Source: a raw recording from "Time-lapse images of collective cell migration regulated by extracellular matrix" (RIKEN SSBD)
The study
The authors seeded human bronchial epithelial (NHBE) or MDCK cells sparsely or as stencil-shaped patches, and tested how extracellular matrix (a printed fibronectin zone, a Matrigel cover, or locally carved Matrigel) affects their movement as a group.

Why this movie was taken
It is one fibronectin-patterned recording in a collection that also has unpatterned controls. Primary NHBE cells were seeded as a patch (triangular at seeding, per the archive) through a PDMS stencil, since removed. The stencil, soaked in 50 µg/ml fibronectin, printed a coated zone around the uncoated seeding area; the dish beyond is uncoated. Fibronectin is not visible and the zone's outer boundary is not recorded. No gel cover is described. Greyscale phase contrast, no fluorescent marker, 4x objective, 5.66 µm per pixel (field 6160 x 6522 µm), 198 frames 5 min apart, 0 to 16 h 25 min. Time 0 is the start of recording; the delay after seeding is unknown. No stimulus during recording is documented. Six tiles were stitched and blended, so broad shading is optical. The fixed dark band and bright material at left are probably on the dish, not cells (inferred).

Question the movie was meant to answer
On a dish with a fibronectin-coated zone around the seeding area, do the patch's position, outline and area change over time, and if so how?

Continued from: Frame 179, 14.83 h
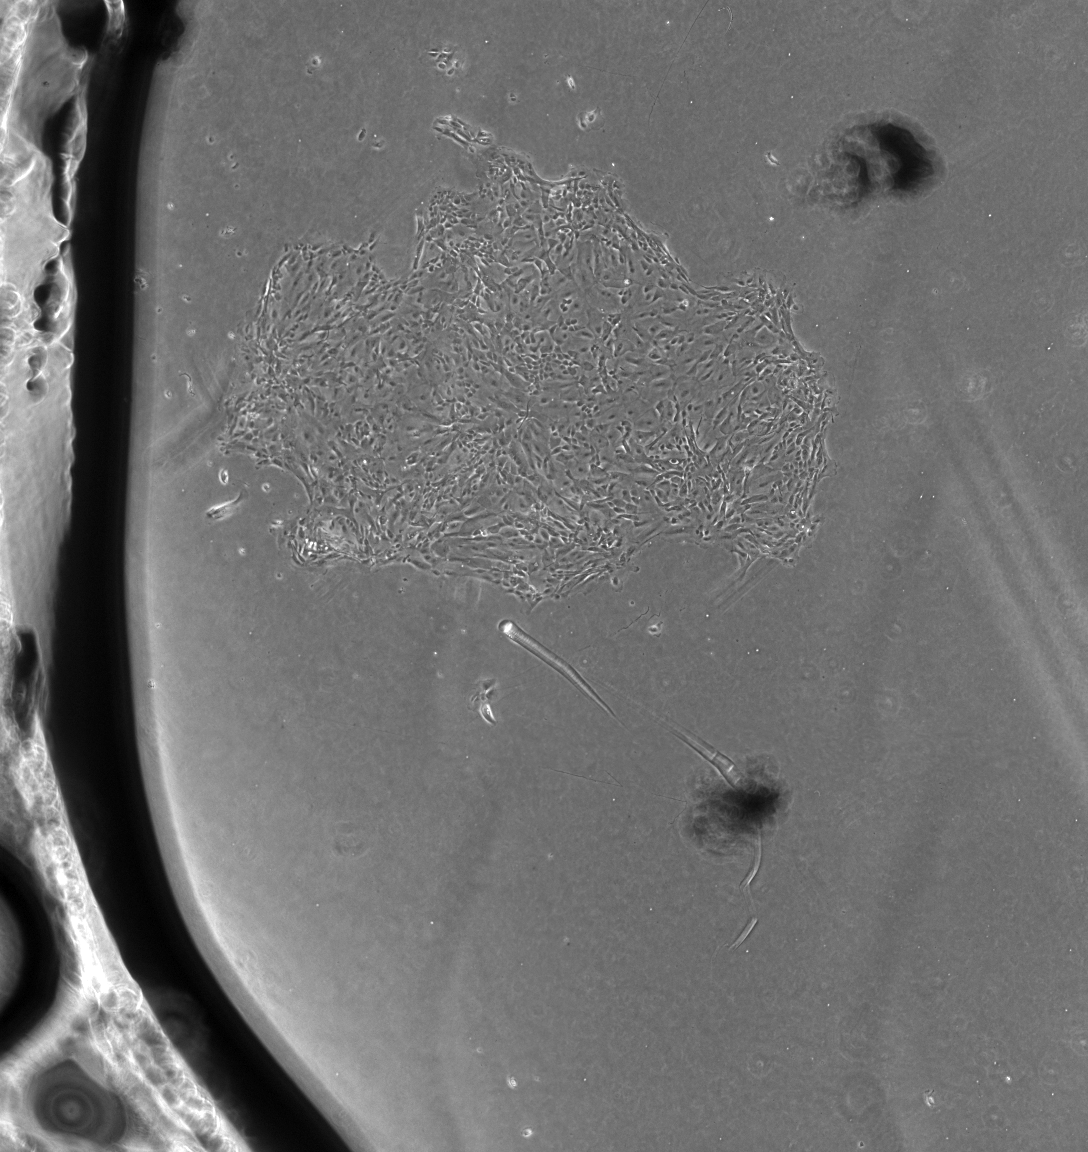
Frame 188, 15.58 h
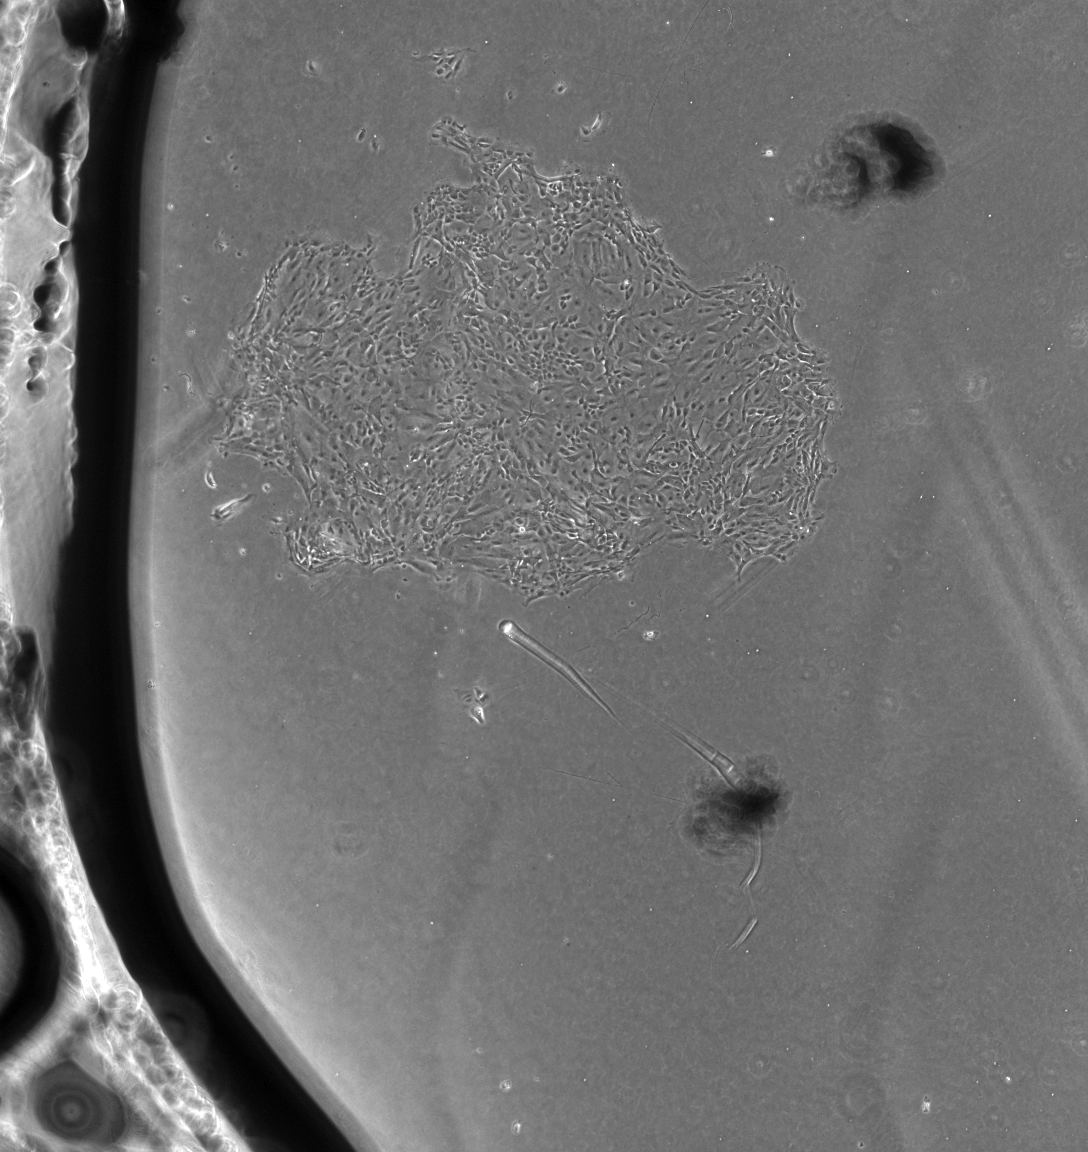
The patch gains cells at its upper lobe while its contracted corner spreads again. The free cluster beyond that lobe flattens and now looks continuous with the sheet, forming an outward-pointing arm. A cell at its near end first elongates toward the lobe's thin leading edge at about 15.2 h, so protrusions probably met across the narrow gap and began building cadherin junctions, although overlap without junctions would look similar.

At the outer end of the star-shaped former island, the bright, bunched cells lengthen and only partly dim as the lower margin there advances by roughly 50 µm. This supports the re-spreading left open earlier: cells are probably flattening as lamellipodia regain grip, though some stay thick.

Inside the sheet, well behind the lower tip, a bright, round, ring-like cell appears by about 15.5 h, perhaps rounding for division or being shed; no daughters are seen yet. The group below the patch loosens into ragged pieces and moves about 60 µm sideways.

Area probably rises slightly, partly by fusion, while the patch as a whole stays put; fibronectin's role remains unresolved.

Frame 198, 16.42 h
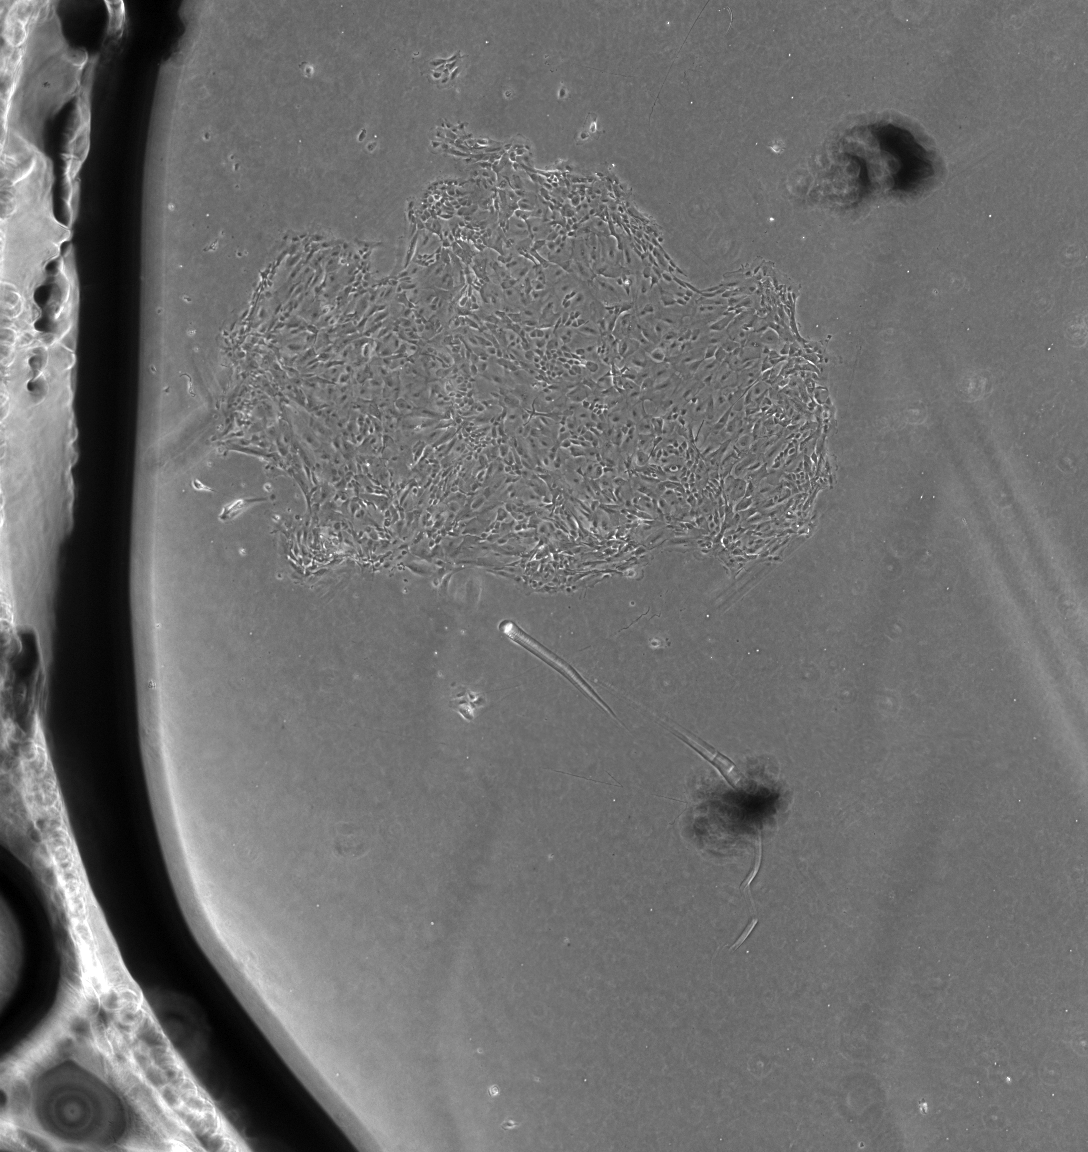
The patch ends the recording still spreading and reshaping its outline rather than travelling. The arm beyond the upper lobe thickens and turns sideways while staying joined to the sheet, which supports the suggested merger. Its cells probably share load across new cadherin junctions, though these cannot be resolved.

The lower tip flattens by roughly 60 µm, probably through weak grip at the point with actomyosin tension along the margin. The roof of the lower arc advances by about 70 to 110 µm while the horn beside it holds, so the arc becomes shallower mainly because cells fill it. The bright round cell behind the tip stays round until about 16.0 h, then loses its halo, and two small dark bodies lie side by side in its place by 16.3 h. That favours division, though daughters cannot be proved without a nuclear label. The group below gathers into a more compact, radially pronged cluster and shifts slightly.

Over 16.4 h, the patch's centre moves only about 100 µm while patch and islands together gain about 45% in area, nearly all of it after about 4.5 h and mostly by spreading rather than fusion. Whether fibronectin guides or limits that spread needs the unpatterned controls and the zone's boundary.

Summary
The patch is a cohesive sheet of primary bronchial epithelial cells. Edge cells protrude and grip the substrate, actomyosin pulls back, and junctions probably pass that load between neighbours. Until about 4.5 h the sheet kept its place and nearly its area, while stray cells cycled between spreading and contraction and the corner lobe lost about 150 µm of its tip. From then on area rose almost steadily, by about 0.15 mm² per hour. By about 6 h cells had largely filled the gap under the bridge beside the corner lobe. Between about 6 and 9.3 h the sheet closed its old bay, merged with two neighbouring islands and formed a long smooth arc along the lower edge. By 11.3 h clefts had filled. A pointed lower tip then withdrew, the lower edge straightened by 14.3 h, and the arc became shallow by 16.4 h. A free cluster probably joined the upper lobe at about 15.6 h.

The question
Partly answered. Outline and area clearly change; position changes little. Segmented together, patch and islands grow from about 4.5 to 6.5 mm², or 45%; the sheet alone grows from 4.2 to 6.5 mm². The two islands were about 8% of the original sheet area, so fusion explains only about a seventh of the sheet's gain. The right flank advances about 300 to 500 µm and the upper lobe about 400 to 600 µm, the left side gains partly by fusion, and the lower edge ends near its start. The centre shifts by only about 100 µm, toward the upper lobe, so this is uneven spreading, not migration as a body. Fibronectin's role is not answered. Over the same 16.4 h a round unpatterned patch also spread, by at least 40% after some 8 h without gain, and a dense fibronectin-patterned patch spread by at least 60% while its centre moved nearly 400 µm. Spread alone is therefore no fibronectin signature. These are single recordings that differ in shape, size and density, and the zone's boundary is unseen.

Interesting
1. The lower tip extends by about 9 to 11 h but retracts by 16.42 h, leaving almost no net advance there, unlike the upper and right edges. Adhesion could be weaker on that side, or the leading cells may have lacked followers. The asymmetry is clear, its cause is not. Labelled fibronectin and traction force microscopy would test this.

2. Area rises by nearly half without obvious thinning of the sheet. Division, flattening or loosening of crowded cells could each supply it. One cell rounds up for about half an hour and is replaced by two small bodies at the end, which suggests that at least some cells divide. The gain is well measured, but cells cannot be counted reliably here. Nuclear labelling, with and without a proliferation blocker, would separate these sources.

3. The former lower island becomes a star, joins the sheet, and by 14.33 h contains a crowded, bright cell group that later partly spreads. Fusion may impose tension that makes weakly anchored corners contract. The sequence is clear, the mechanism speculative. E-cadherin and myosin reporters, with laser cuts at the junction between the two bodies, would test it.

